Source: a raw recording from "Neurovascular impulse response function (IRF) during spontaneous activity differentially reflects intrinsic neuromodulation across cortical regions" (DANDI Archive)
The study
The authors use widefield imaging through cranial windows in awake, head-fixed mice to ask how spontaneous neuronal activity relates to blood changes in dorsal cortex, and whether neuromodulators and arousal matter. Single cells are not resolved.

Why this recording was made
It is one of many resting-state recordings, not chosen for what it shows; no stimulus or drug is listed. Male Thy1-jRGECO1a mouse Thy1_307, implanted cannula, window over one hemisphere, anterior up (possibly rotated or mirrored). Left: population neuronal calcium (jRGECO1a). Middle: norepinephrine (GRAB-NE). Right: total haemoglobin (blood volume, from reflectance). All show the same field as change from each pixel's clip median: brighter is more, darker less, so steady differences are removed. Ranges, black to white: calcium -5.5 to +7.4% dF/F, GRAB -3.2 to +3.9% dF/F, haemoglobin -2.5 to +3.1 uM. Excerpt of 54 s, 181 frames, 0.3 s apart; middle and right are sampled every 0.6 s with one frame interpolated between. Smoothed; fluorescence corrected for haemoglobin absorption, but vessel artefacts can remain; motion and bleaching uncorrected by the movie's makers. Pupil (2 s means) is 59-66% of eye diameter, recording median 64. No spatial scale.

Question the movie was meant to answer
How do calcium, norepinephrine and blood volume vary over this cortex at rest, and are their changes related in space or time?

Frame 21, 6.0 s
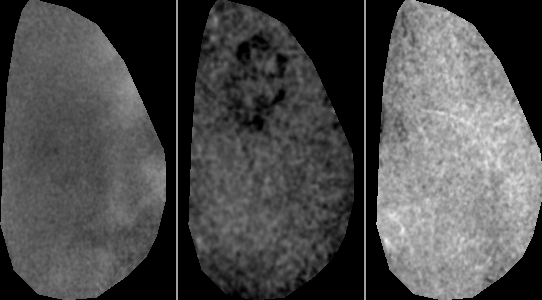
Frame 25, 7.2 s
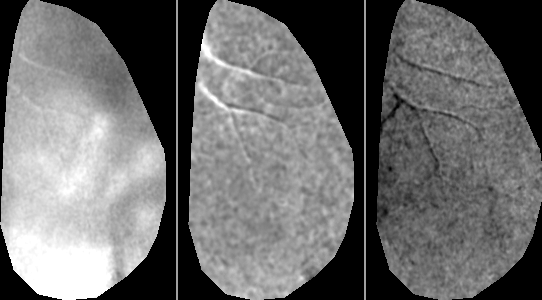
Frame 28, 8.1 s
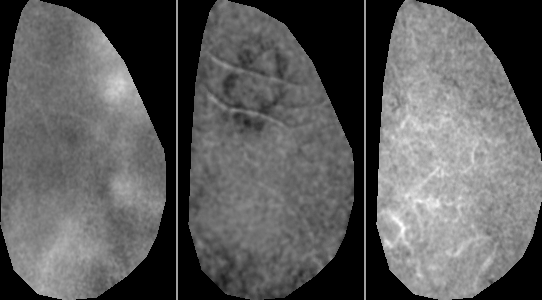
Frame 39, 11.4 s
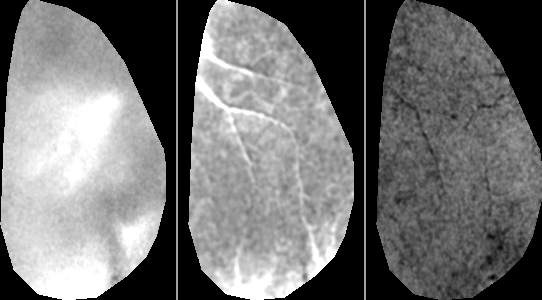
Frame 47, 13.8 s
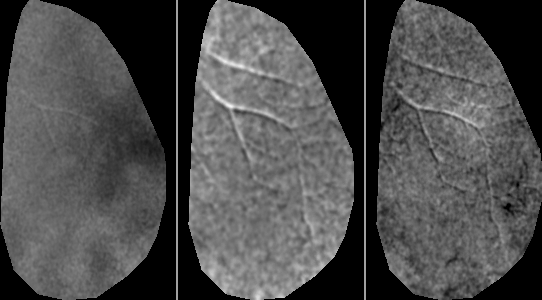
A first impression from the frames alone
One central-lateral arteriole-like branch often fills and empties out of step with the rest of the hemisphere. Seen: this branch, or branches right beside it, is emptier than its surroundings at 4.5, 10.8, 11.4, 23.1 and 29.1 s. It is fuller than depleted surroundings at 18.3, 24.6, 33.9, 42.0 and 43.2 s. Between 23.1 and 24.6 s it changes from darker to brighter than nearby tissue while the hemisphere empties. The notes treat its retained blood at 42.0 s as a single local response, but departures in both directions recur all through the clip. Established: arterioles can show vasomotion and react to local neurons. Inference: this segment may have its own vasomotor rhythm or a longer lag than the shared signal, or two adjacent vessels may be opposed. Sideways movement across a vessel edge could mimic this.

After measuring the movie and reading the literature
One thin brain vessel fills slightly early
In one 54-second clip of one resting mouse, a thin vessel on the brain surface filled and emptied with the same roughly three-second rhythm as the cortex around it but a fraction of a second earlier, so it often looked out of step; why it is early is untested.

What could not be tested comes first: vessel type, focus shifts and the full-rate trace are out of reach in these processed maps, and the lead does not fully repeat.

The reader saw one arteriole-like branch repeatedly emptier or fuller than its surroundings. The pixels show two vessels. Branch A runs obliquely from the lateral edge to the lower long vessel; vessel B-E crosses it and is continuous in another recording of this mouse. Nine of ten listed events belong to A, in the stated direction. At 42 s A is dark and the bright arc is B. Several quoted frames are interpolated, but the events survive on real samples.

A's departures have twice the scatter of random lines, and its two ends, outside the crossing, agree (r 0.71). Yet A is mostly in step: flank gain alone explains 87% of its raw variance. What distinguishes it is a lead of 13-17 degrees, 0.12-0.15 s, in both halves of the clip. None of 125 other vessel segments leads as much. The proposed longer lag has the wrong sign.

A lead this small leaves a quarter-cycle residue once the surroundings are subtracted. A lag model fitted elsewhere in the clip gives the right sign for 30 of 31 large departures. It does not give their size: 39% of excess variance is predicted, the dark events are strongly underpredicted, and a residue shared along A remains (r 0.44). A smaller rhythm of A's own is therefore possible.

Motion produces paired edges in the long vessel but not in lateral A; medial A is ambiguous. Vessel residue in the calcium panel, sampled twice as fast, supports a true 0.3 Hz rhythm, but a quarter-sample lead is inferred from phase. Local calcium explains almost nothing.

In a second recording the lateral end leads by 8 degrees (0 of 115 segments as much), while the medial end is ordinary (14 of 115). Under receptor blockade the rhythm is too weak to test. In another mouse none of 114 segments leads by 13 degrees. In the second recording's surge, B gained on its flanks and A lost on its own, so A behaves unlike B.

Artery-to-vein delays near 0.3 s and independently oscillating neighbours are described (PMC12361817), as is early emptying of draining and meningeal veins (PMC11931294). The record mentions no single-vessel timing; the source paper was not found. This is one vessel in one mouse, a modest instance of vessel-specific timing.

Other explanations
1. An independent vasomotor rhythm in A, partly or wholly (about 20%). For: underpredicted amplitudes and leftover r 0.44 along A. Against: same 0.32 Hz peak as the field, stable lead in both halves, sign predicted in 30 of 31. Needs a longer 10 Hz trace; not possible here.

2. A longer lag (under 3%): wrong sign at both ends, both halves and all five bands.

3. Two adjacent vessels opposed: true of the 42 s event (1 of 10); not needed for the other 9.

4. Sideways motion (about 5%): lateral A is single-signed (antisymmetric SD 0.14, symmetric 0.37); the long vessel, the positive control, shows paired edges (0.49, 0.31). Against me: medial A has antisymmetric SD 0.34, equal to its symmetric part, correlated 0.81 with A's excess; a centre line about 1 px off would do this but it was not redrawn. Four motion proxies explain 15% in-sample.

5. Focus or out-of-plane motion (about 5%): could be symmetric; not testable in these processed maps.

6. Local neurons (about 5%): best r with local calcium 0.27, just above the shift-null 95th percentile 0.24.

7. Movement-linked dural or meningeal vessel (about 5%): precedent in PMC11931294 and PMC4181491; here the largest |r| with body movement is 0.37 among 10 values (two ends, five lags), in 2 s bins too coarse for this rhythm.

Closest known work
Nearest, opened: PMC12361817 (passages). Awake mouse laser speckle, 0.05-0.25 Hz. Same: oscillation appears in arterial walls first and reaches veins 0.33 +/- 0.58 s later, a delay of the size seen here; its introduction says neighbouring arterioles may oscillate independently. Differs: flow rather than haemoglobin, slower band, pooled vessel classes. Left as new: only that one named branch leads at 0.31 Hz in total haemoglobin, in one mouse.

PMC11931294 (passages): awake HbT imaging; draining and meningeal veins lose HbT early at locomotion onset while other pial vessels rise later. Differs: locomotion-triggered.

PMC4181491 (abstract): most dural vessels constrict in locomotion, pial vessels dilate. Differs: two-photon diameter, locomotion.

PMC11023696 (passages): spontaneous and 0.25 Hz visually entrained vasomotion, nearly synchronous across cortex. Differs: the synchrony is stimulus-driven.

PMC4922613 (passages): global and local haemodynamic components; fitted weights differ strongly between vessels and nearby pixels. Differs: no branch phase.

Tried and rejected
Decimation alias: not supported by the faster calcium panel for the long vessels. Sideways motion: not supported for lateral A, ambiguous for medial A. Local calcium drive: negligible. Gain without lag: predicts none of the excess (-0.02 cross-validated). Body movement: no clear relation, coarse bins. Random lines were first used as control, then replaced by vessel-matched segments; the matched set in rec_16137859 gives meaningless phases (-176 to +179 deg) because the rhythm is weak. A itself was drawn by hand after the reader pointed to it. Two scripts crashed and were rerun. Not run: focus test, 10 Hz trace, vessel diameter, oxygenation for artery or vein.

